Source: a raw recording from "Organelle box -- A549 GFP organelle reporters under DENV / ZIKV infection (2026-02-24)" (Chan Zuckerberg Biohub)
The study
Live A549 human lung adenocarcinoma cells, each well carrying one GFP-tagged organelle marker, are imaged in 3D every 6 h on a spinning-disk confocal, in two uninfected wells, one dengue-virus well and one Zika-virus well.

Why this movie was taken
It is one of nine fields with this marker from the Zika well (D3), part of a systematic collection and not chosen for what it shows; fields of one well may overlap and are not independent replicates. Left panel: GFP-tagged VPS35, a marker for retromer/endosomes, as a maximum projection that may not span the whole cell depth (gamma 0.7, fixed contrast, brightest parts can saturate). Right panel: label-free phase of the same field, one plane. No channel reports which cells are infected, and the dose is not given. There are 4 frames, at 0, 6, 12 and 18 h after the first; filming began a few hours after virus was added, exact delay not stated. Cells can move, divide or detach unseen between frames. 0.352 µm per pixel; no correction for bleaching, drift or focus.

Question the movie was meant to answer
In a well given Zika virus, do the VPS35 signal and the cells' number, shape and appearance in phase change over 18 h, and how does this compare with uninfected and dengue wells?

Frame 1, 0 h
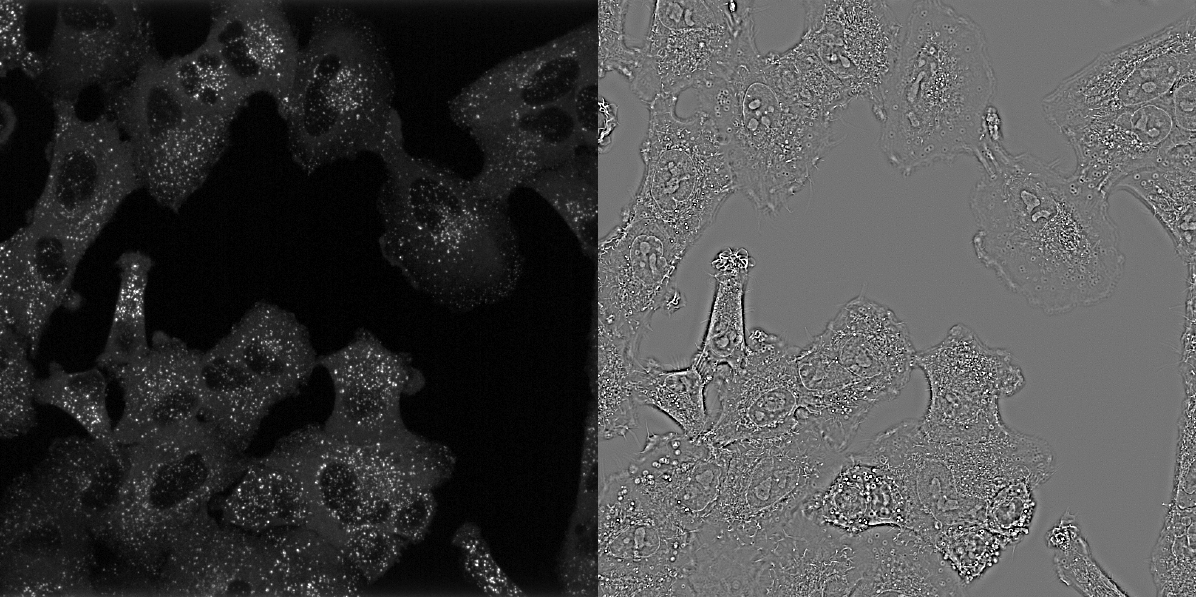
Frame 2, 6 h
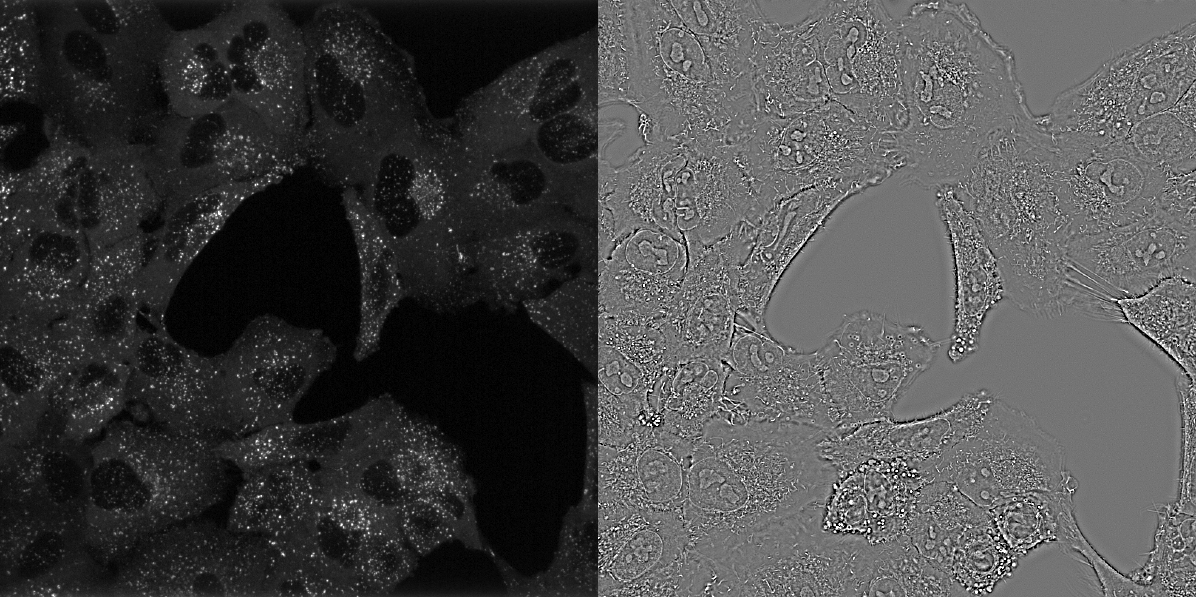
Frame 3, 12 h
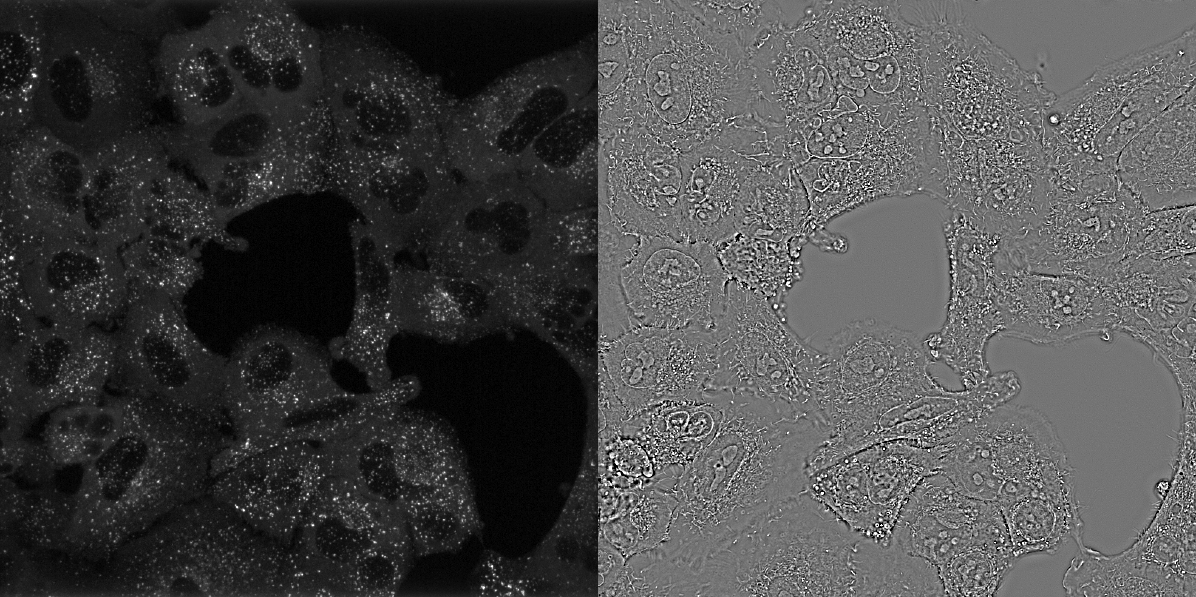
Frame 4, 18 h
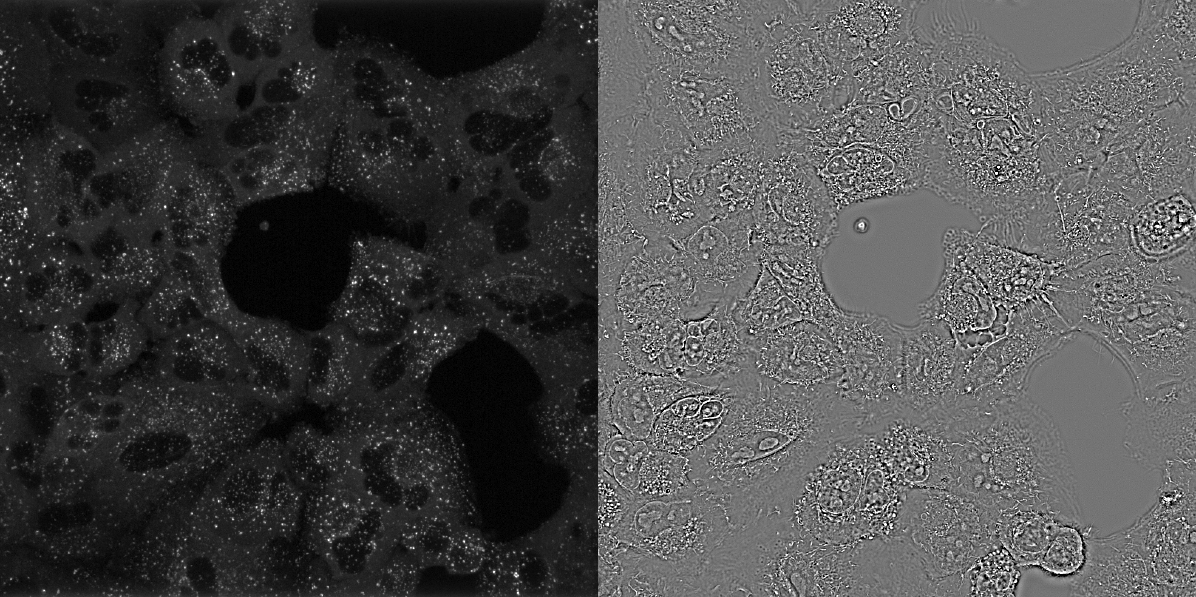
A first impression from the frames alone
Lobed, cleft or clustered nuclear shadows rise from a few cells to about half. The frames show nuclei that are mostly single ovals at 0 h, with several two- or three-lobed or clustered shadows at 12 h and about half at 18 h. In the earlier comparison, scored by eye with field names hidden, strongly altered shadows were 40-50% in two Zika fields and one dengue field against 11-14% in uninfected fields. From other work, flavivirus replication membranes build up beside the nucleus and can indent it. Inference: a field-level nuclear change appears while retromer and cell attachment look ordinary, so it may be an earlier label-free sign of infection than rounding. Failed cytokinesis, cell fusion or vacuoles could also contribute, and an automated outline measure did not separate the wells.

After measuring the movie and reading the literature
More notched, lobed nuclei in virus wells
In one field of human lung cells given Zika virus, strongly lobed or cleft nuclei went from 2 of 11 to 11 of 21 in 18 hours, and notched or lobed nuclei were commoner at the end in three virus-well fields (43 of 55) than in three uninfected fields (22 of 55), which fits, but does not prove, the published bending of the nucleus around the viral replication compartment.

Retromer-GFP is excluded from the nucleus, so nuclei show as dark shadows. The first reader saw them go from ovals to lobed or clustered shapes in a Zika-virus well.

What cannot be tested comes first: no channel marks infection, the data are projections, and each virus has one well. Cause and mechanism therefore stay open.

In the main field the change is there. In shuffled crops with field names hidden, strongly lobed or cleft shadows rose from 2 of 11 at 0 h to 11 of 21 at 18 h. The wider claim is narrower than the reader put it. Notched or lobed nuclei at 18 h were 43 of 55 in three virus-well fields and 22 of 55 in three uninfected fields, having been alike at 0 h (17 of 34, 21 of 43). But the strong class did not clearly rise in the other Zika field (3 of 10 to 5 of 14) or the dengue field (4 of 13 to 4 of 20).

An automatic outline measure gives mixed support. At 18 h 55% of outlines in virus fields were below solidity 0.85 against 33% in uninfected fields, but at 0 h it was already 52% against 34%, so by that cut-off only the main field rises. The deepest irregularity does rise, 22 to 37%, against 20 to 10%. Permuting fields gives p=0.05, its minimum, at 18 h and also at 0 h.

Could projection make this? Overlying endosomes can cut false notches, and small fragments can be vacuoles. Many outlines match rims and nucleoli in phase, by eye, and endosome contrast is not higher in the virus fields, so it is unlikely to be the whole story.

The best explanation is indentation by the membrane compartment flaviviruses build beside the nucleus, at about 60%. Nuclei curve round a granular zone, but GFP within the notch did not differ between groups. Well differences and abnormal division remain possible.

The biology is already in print: in Zika-infected astrocytoma cells the nucleus is 'typically distorted into a concave bean-like shape' next to the viroplasm, and dengue forms similar viroplasms (PMC8699624). What is left as new is a count in live A549 cells and, in one field, multi-lobed shapes; I did not find either in the passages and searches made. That lobing precedes rounding was not tested. Scoring all fields in 3D and staining the same cells for viral RNA, DNA and lamin would decide it.

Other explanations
1) Well or field difference unrelated to virus: about 20%. For: automatic outlines differ in the same direction at 0 h (0.52 vs 0.34), one well per virus, puncta contrast differs between wells. Against: blind scores equal at 0 h; both virus wells agree at 18 h.
2) Abnormal or failed mitosis, giving multilobed or micronucleated cells: about 12% as main cause. For: clustered shapes; an uninfected field also has a multinucleate-looking cluster. Against: three picked nuclei seem to change in place, but a division within 6 h is not excluded.
3) Crowding: about 3%. Final cover is 89% in the main field and 89-92% in uninfected fields, against; dengue 96% and Zika_0 100%, for.
4) Projection, focus or segmentation: about 5%. Overlying endosomes or cytoplasm can cut a false notch in a projected shadow. Against: puncta contrast is, if anything, higher in uninfected fields, phase texture changes little, and phase outlines match many shadows; in parts of the main field at 18 h nuclear rims are faint, for.
5) Vacuoles posing as nuclei in small clusters: possible; nucleoli not checked one by one. 6) Cell fusion: not tested.

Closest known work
Nearest, opened: PMC8699624. Zika in SNB19 astrocytoma cells: at 24 h 79% of infected cells have a mature viroplasm and 'the nucleus is typically distorted into a concave bean-like shape' beside it; dengue 2 forms similar toroidal viroplasms and appears slower. Same: virus, concave nucleus, time range. Different: here live A549 cells, a count against uninfected wells, some multi-lobed or cleft outlines, and no viral marker. Left as new: the count in A549 and, in one field, the multi-lobed form.
Also opened, passages only: PMC10754076, replication compartments converge beside the nucleus, nuclear shape not mentioned; PMC7708840, crescent-shaped perinuclear ER in Zika-infected U87 cells, nuclear shape not mentioned; PMC10766649, SUN2 of the nuclear envelope aids flavivirus replication, A549 among the cell lines, no nuclear shape change found; PMC7381349 and PMC13517270, none found. Not opened: PMC5303270, Zika and spindle positioning.

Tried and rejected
First outline threshold took in cell edges and gaps; replaced by blind scoring and by a darkness/edge filter. GFP in the nuclear notch as a trace of the compartment: no group difference (a check failed on a function name). Phase texture as focus proxy: no shift that would explain the result. The first reader's remark that an automatic outline measure did not separate wells is only partly overturned: nuclei differ at 12 and 18 h, but fields overlap in time course and the field-level test is no stronger at 18 h than at 0 h. Not done: all nine fields, full tracking, a link between lobing and detachment.

